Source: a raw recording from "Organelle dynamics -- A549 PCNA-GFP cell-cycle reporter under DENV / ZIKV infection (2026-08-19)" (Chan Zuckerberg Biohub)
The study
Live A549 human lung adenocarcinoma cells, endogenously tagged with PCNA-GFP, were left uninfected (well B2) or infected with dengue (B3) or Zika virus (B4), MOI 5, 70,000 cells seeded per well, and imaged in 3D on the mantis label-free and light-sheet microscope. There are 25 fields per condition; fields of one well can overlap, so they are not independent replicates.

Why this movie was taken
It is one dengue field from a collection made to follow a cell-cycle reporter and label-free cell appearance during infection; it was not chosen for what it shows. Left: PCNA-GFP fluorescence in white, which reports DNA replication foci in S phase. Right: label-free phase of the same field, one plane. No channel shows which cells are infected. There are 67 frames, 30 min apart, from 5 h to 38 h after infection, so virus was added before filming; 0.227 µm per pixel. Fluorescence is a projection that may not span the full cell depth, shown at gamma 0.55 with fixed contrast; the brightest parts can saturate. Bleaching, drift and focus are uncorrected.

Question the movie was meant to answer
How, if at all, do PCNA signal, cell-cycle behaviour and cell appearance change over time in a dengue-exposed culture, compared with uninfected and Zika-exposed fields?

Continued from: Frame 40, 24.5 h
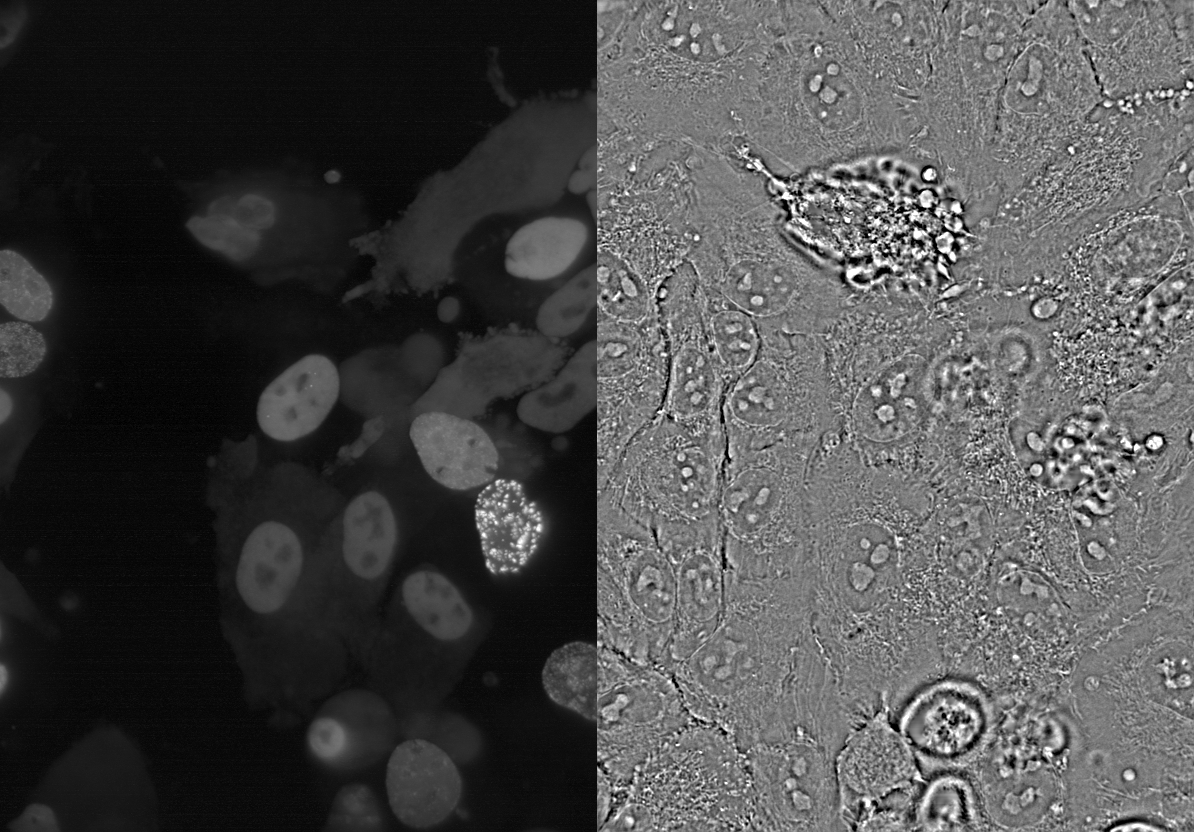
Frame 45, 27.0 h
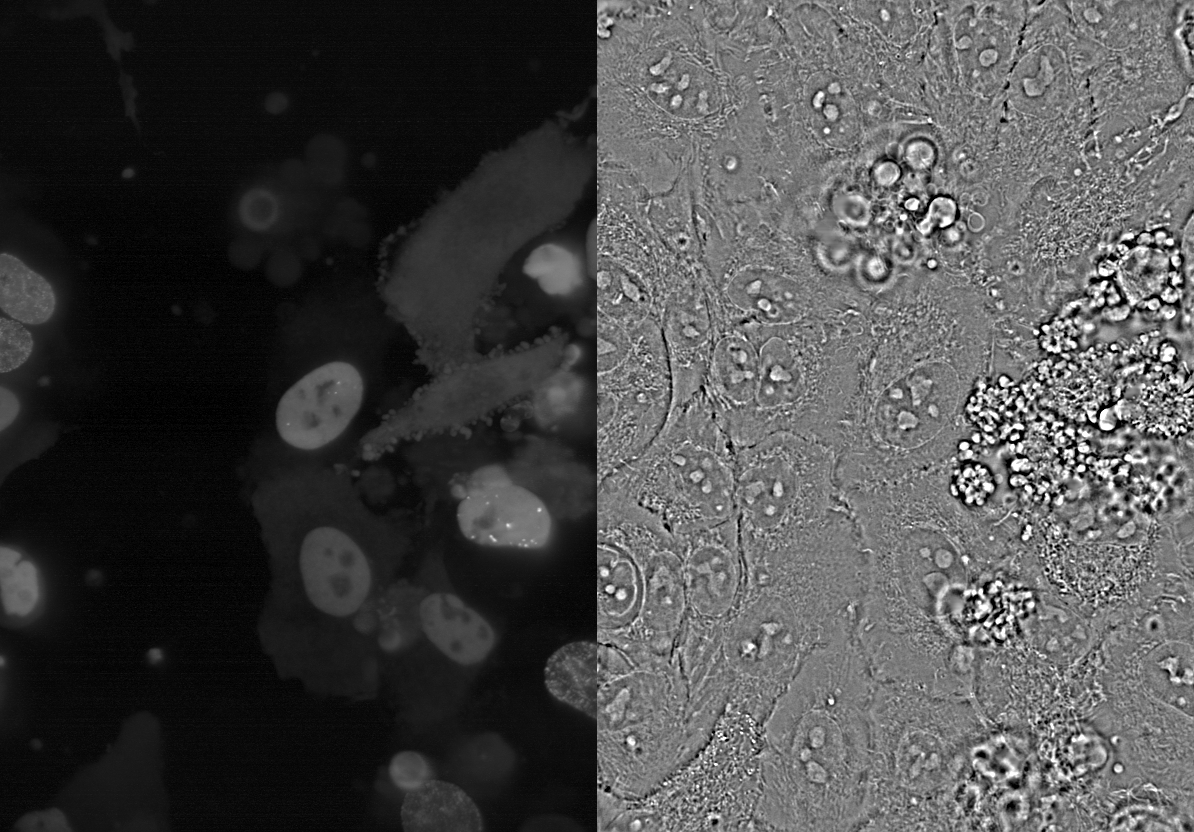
Cell death now comes in a burst at the right of the field, where neighbouring cells collapse within about an hour. The large smooth nucleus there, diffuse since about 20.5 h and so some 6 h in a G2-like state without dividing, becomes indented by 26.0–26.5 h and compact by 27.0 h. The nucleus beside the lower sheet-like cell breaks up by 26.5 h. The nucleus touching the late-S one, which unloaded most clamps at 22.0 h, is intact at 26.5 h, then apparently reduced to a small PCNA-rich remnant by 27.0 h, as phase fills with blebs. The middle of three smooth nuclei, one of the daughters born at 19.5 h, fragments sooner, between 25.0 and 25.5 h. Such speed fits caspase-driven apoptosis, but whether dengue, stress or neighbours' signals trigger it is unknown.

The multinucleate cell is confirmed dying: it rounds for about 1.5 h, then breaks into large blebs as its PCNA fades.

The right-hand late-S nucleus meanwhile unloads most clamps, keeping a few puncta over diffuse PCNA, about 17 h after its foci appeared at 10.0 h. At the bottom, fine foci are visible again by 27.0 h in the place of the nucleus that had turned smooth, so either its replication had paused or another nucleus has replaced it. The sheet-like cells persist with increasingly blebbed margins.

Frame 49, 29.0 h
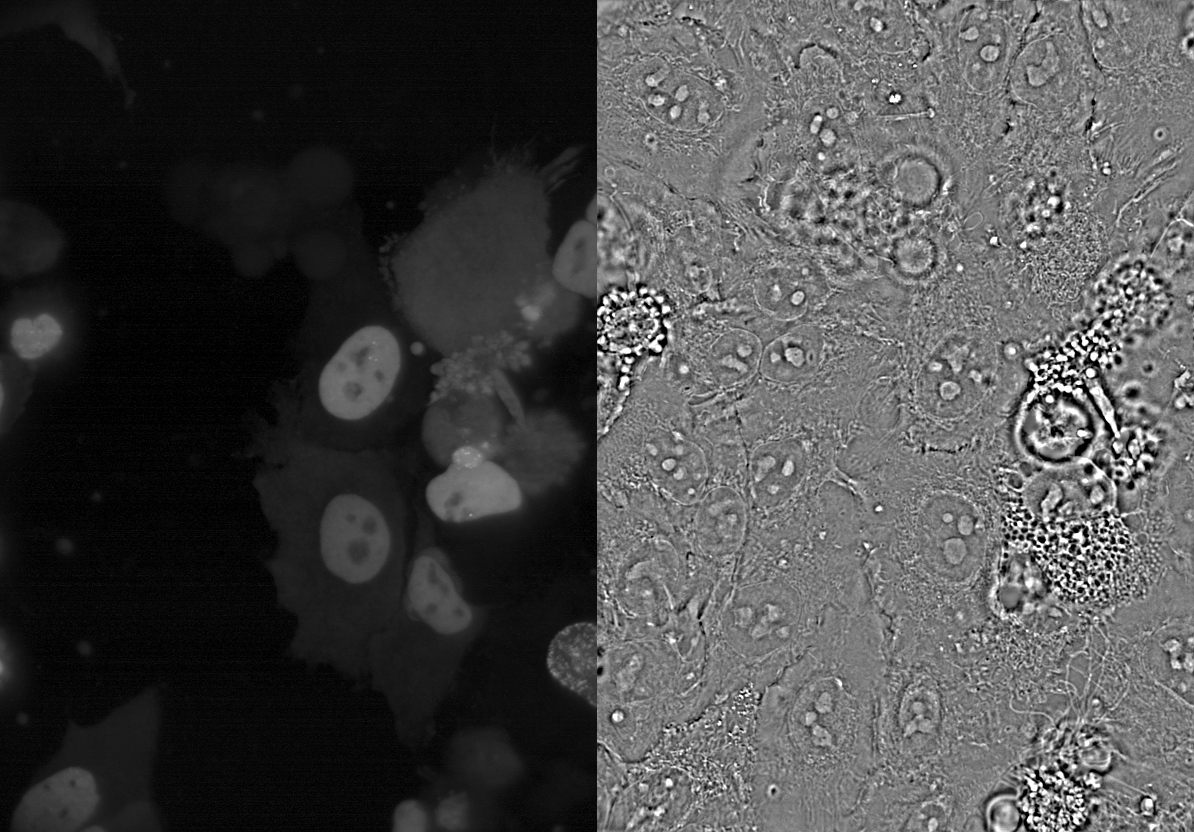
Death reaches more cells, including ones still copying DNA. The lower sheet-like cell is extended at 27.5 h but collapses into a blebbing mass by 28.0 h and fragments by 29.0 h, some 20 h after its mitosis; the upper one, born in a different division, shortens, leaving fibres behind. The bottom cell, with fine PCNA foci at 28.0 h, gives way by 28.5 h to a contracted mass with retraction fibres. A left-edge cell, probably one of the S-phase pair, condenses by 29.0 h. Beside the former late-S nucleus, the condensed remnant holds bright PCNA clumps at 28.0–28.5 h, then shrinks and dims beside a swollen, faint body, perhaps as membranes fail.

That nucleus loses nearly all its puncta, consistent with G2, but its cell now has coarsely vesiculated cytoplasm, probably stress. The surviving central nucleus, the one that left late S under the dead pair's remnant at 20.0 h, keeps a few puncta and has not divided 9 h later, a longer G2-like delay than earlier cells showed; residual replication or repair could explain it.

Many cells with scarcely detectable PCNA remain flat and intact, so death is uneven, but infection, reporter level and light sensitivity cannot be separated.

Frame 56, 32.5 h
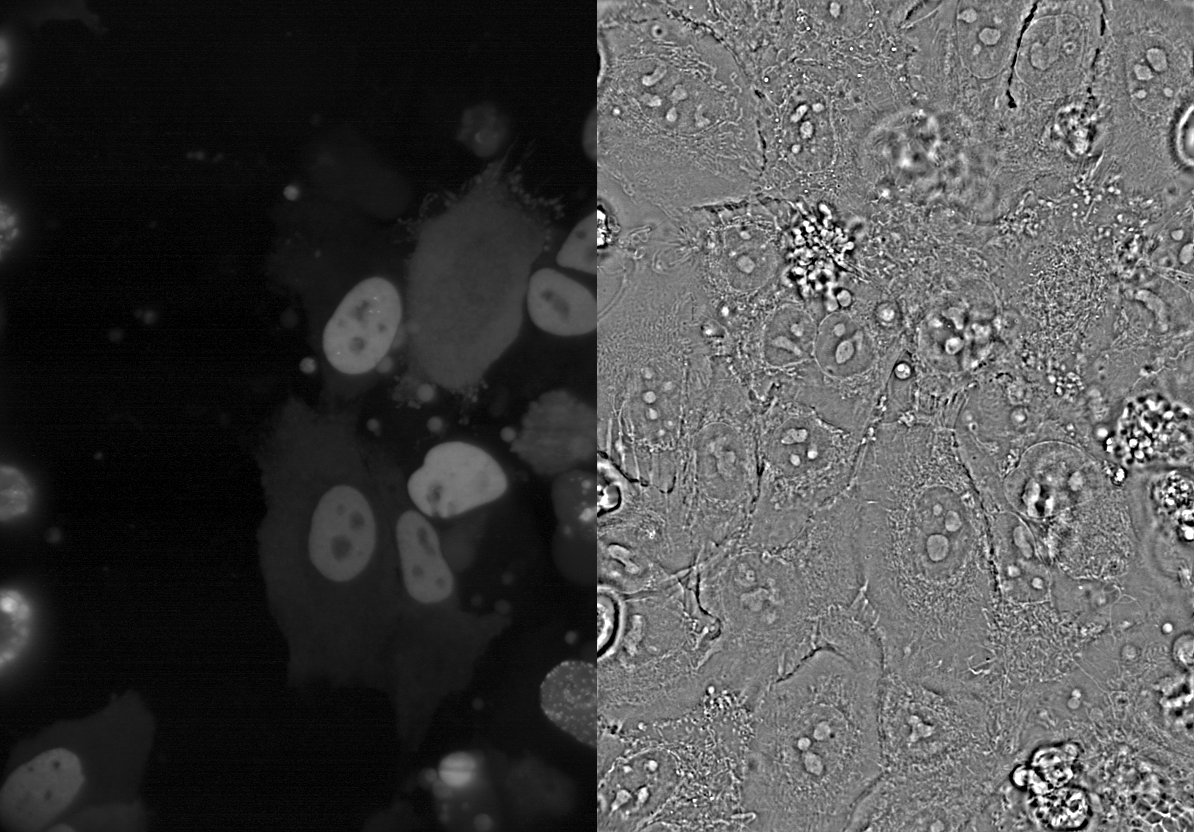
The survivors stall more than they cycle: no division is evident over these 3.5 h. The central nucleus still holds a few puncta over diffuse PCNA, now about 12.5 h after its late-S clusters unloaded, which strengthens the case for a G2-like arrest, perhaps from incomplete replication or repair. The former late-S nucleus also stays bright and smooth without dividing. Of the two smooth nuclei below, one is the surviving daughter born near 19.5 h; the other belongs to a spread cell that has stayed in view for some 20 h without S-phase foci, so it is probably held in G1 or resting. The right-edge nucleus keeps scattered foci, as it has since it came into view near 21.5 h, so its S phase is slow.

The corpses between these cells break down. The collapsed sheet-like cell rounds into bodies by 30.0 h and is scattered vesicles by 32.0 h, while the other sheet-like cell stays spread without a visible nucleus. The coarse vesicles lie all around the former late-S nucleus, within its own cytoplasm, and are largely gone by 31.0 h, so this stress was reversible. A granular corpse appears over low-PCNA cells at 32.5 h, from local death or settling. Dengue's role remains untested here.

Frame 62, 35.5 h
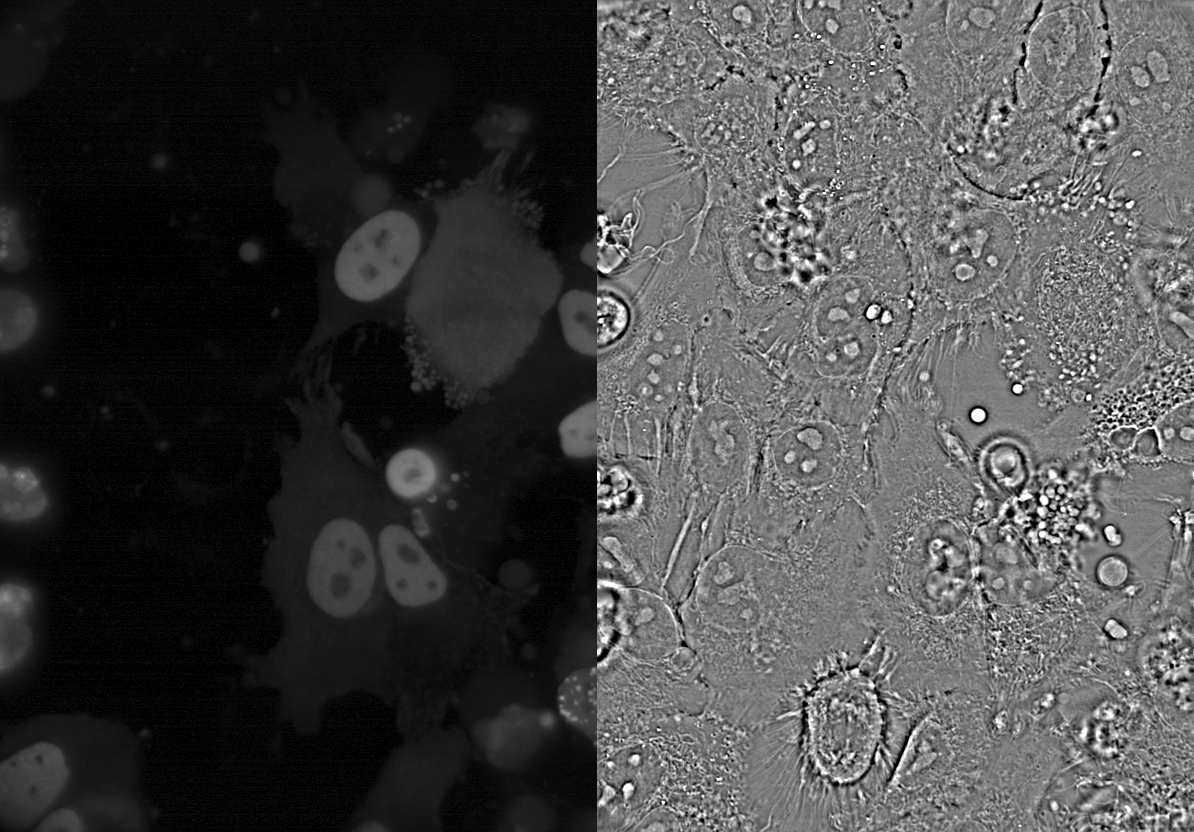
The former late-S cell dies before it divides, so its G2-like stall of about 7 h ends in death. Its large nucleus stays smooth and PCNA-rich through 34.0 h, then collapses by 34.5 h inside a blebbing, granular mass. By 35.5 h it is a small, ring-like PCNA body with fragments beside it. Collapse within 30 min after hours of apparent stability fits a rapid apoptotic-like commitment; unresolved DNA damage, infection or stress could precede it.

The central nucleus loses its last puncta between about 34.5 and 35.5 h, so lingering replication or repair may finally have ended, yet it still does not divide. The two smooth nuclei below survive the neighbouring death without S-phase foci, while the right-edge nucleus keeps its foci. The sheet-like cell carries more PCNA-filled blebs along its lower margin, still without a visible nucleus.

The low-PCNA cells do divide. One near the bottom shows a rosette of condensed chromosomes in phase at 35.0 h and by 35.5 h has contracted onto radial retraction fibres with two bands inside, probably anaphase. A large one at the upper left loses its nucleoli by 34.5 h and contracts at 35.0 h, probably also mitotic. Foamy, vacuolated cytoplasm at the right edge and upper left suggests stress, not specifically dengue.

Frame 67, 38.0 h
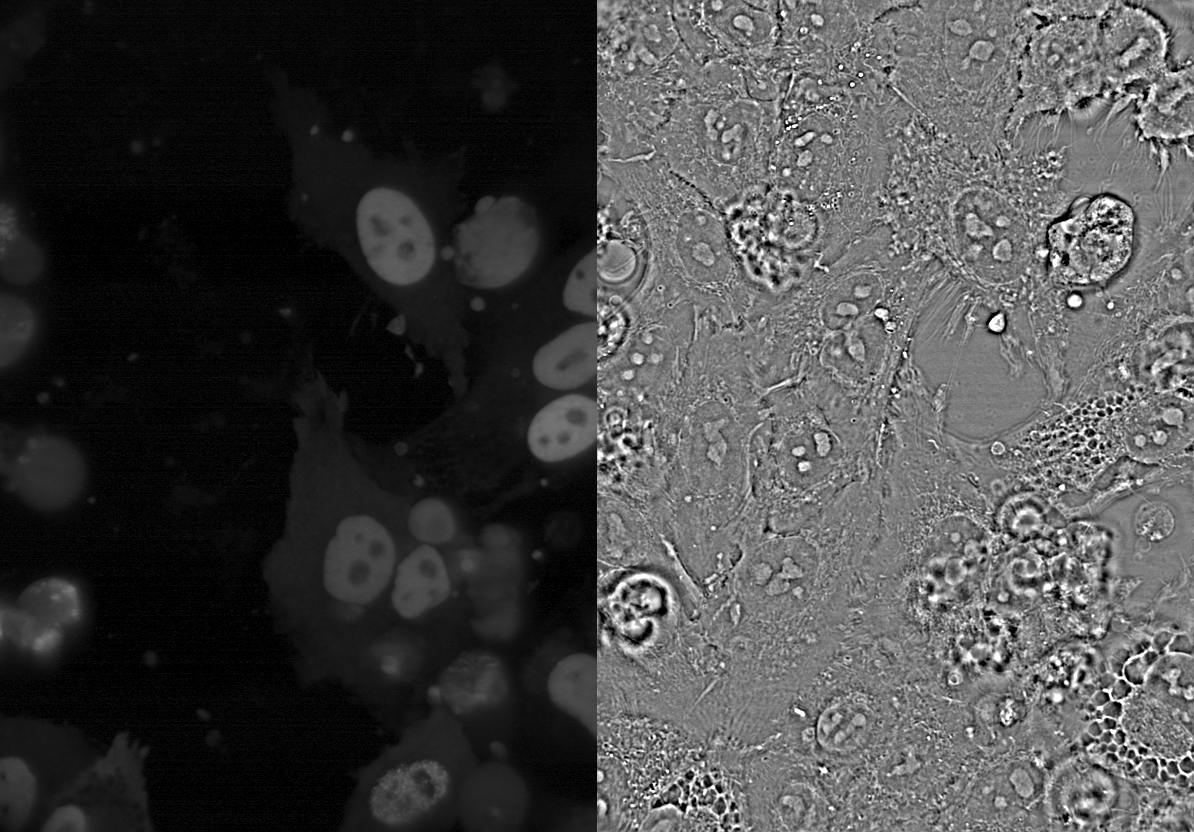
The sheet-like cell finally dies, about 21 h after the division that left it without a visible nucleus. It is still spread at 36.0 h, collapses into a densely blebbed mass by 36.5 h and is a compact sphere by 38.0 h. Such abrupt contraction and blebbing is apoptotic-like.

Division has not stopped in cells with scarcely detectable PCNA. The bottom cell re-flattens by 36.0 h and two nuclei lie in its place by 36.5 h, and the upper-left one has also flattened, with two nuclei by 36.0 h. At the upper right, another shows a plate-like band at 37.0 h and rounds at 37.5 h; blebbed bodies re-spread by 38.0 h, probably daughters.

Replication also persists: a focus-filled nucleus moves into view at the bottom. The right-edge nucleus loses its foci by 36.5 h, probably finishing an S phase that lasted at least 14 h, while large vacuoles expand around it; similar vacuoles appear at the lower left. ER-derived vacuolation is known in Zika infection (PMC6971992), but stress could produce it. The central nucleus remains undivided about 18 h after its late-S clusters unloaded, strengthening the arrest reading. Only matched uninfected and Zika fields can test dengue's contribution.

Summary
PCNA loads onto DNA as foci during S phase, disperses through the nucleus in G2 and spreads through the cell at mitosis, so it reports each cell's progress. Until about 15 h, these cells cycle asynchronously. Fine foci become large late-S clusters and then unload, and followed cells divide after G2 periods of about 1.5–4 h; most daughters flatten and re-import PCNA over hours. S phase is slow in some: two followed nuclei kept foci for at least 14.5 h and about 17 h. From 15.5 h, apoptotic-like death joins the cycling: cells contract, nuclei fragment and PCNA fades as corpses break down. A multinucleate cell collapses at 23.5–24.5 h and breaks up by 27 h, when neighbouring cells also die in a burst. The last division seen in a PCNA-bright cell is at 19.5 h; later, such cells mostly stall with smooth nuclei or die. One stays undivided about 18 h after its late-S clusters unloaded, and another dies at 34.5 h. Yet low-PCNA cells divide at 35–38 h, one nucleus is still replicating at 38 h, and large vacuoles fill some cytoplasms.

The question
This movie answers the question partly. Within this dengue-exposed field, PCNA foci and division are frequent early (5–15.5 h), death accumulates from 15.5 h and clusters at 23.5–29 h, and late cells include stalled, smooth nuclei and vacuolated cytoplasm (29–38 h). Nuclei with foci average 4.0–4.5 per frame up to 21 h and 1.0–1.8 after 27 h. The 5.0 and 11.0 h frames show active replication; 18.5 and 24.5 h show replication beside death; 38.0 h shows smooth nuclei, corpses and vacuoles, with one focus-filled nucleus.

Comparison fields point the same way. Granular, high-contrast material, mostly corpses, rises from about 1% to 13% of the area here, from 3% to over 20% in a second dengue field and from 3% to 9% in one Zika field, but stays below 5% in three uninfected fields. Nuclei with foci become scarce in the second dengue field too, and in the Zika field from about 16 h, but persist in the uninfected ones, where PCNA-bright cells still enter mitosis or divide at 38 h. Death and declining replication are therefore associated with virus exposure. The stall is less specific: in one uninfected field a binucleate cell's smooth nucleus also stays undivided from 20 to 38 h, while its partner keeps foci. Cause in single cells is not answered: no channel marks infection, each condition is one well, cells move in and out of view, and light stress is uncontrolled. All fields scored blind, with an infection marker, are needed.

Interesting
1. Two sheet-like cells kept PCNA throughout the cytoplasm and showed no nucleus in phase until they died about 20 h later. They came from two different mitoses, at 8.0 and 15.0 h. After the second, the sister carried two stacked or lobed nuclei, so both chromosome sets probably went to one daughter. Confidence is high for the missing nucleus in the upper cell, moderate for unequal segregation, low for a viral cause. A DNA dye and lamin marker, with mitoses counted in uninfected wells, would test it.

2. Late PCNA-bright cells stalled while low-PCNA cells divided. A DNA-damage checkpoint, infection or greater light sensitivity of the brighter cells could explain this; low to moderate confidence, from few cells. Test with a FUCCI reporter, γH2AX and p21 staining, reduced light and per-cell viral antigen.

3. Foamy vacuoles surrounded nuclei at 28–30.5 h, clearing by 31 h, and again at 34–38 h, including one that had probably just finished S phase. They could be swollen ER, endolysosomes or lipid droplets; dengue activates the unfolded-protein response in A549 cells (PMC2045667), and Zika can swell ER into vacuoles (PMC6971992). I am confident of the vacuolation but not of its origin. ER, LAMP1 and lipid labels with dengue NS3 staining would separate these, alongside uninfected and Zika wells.

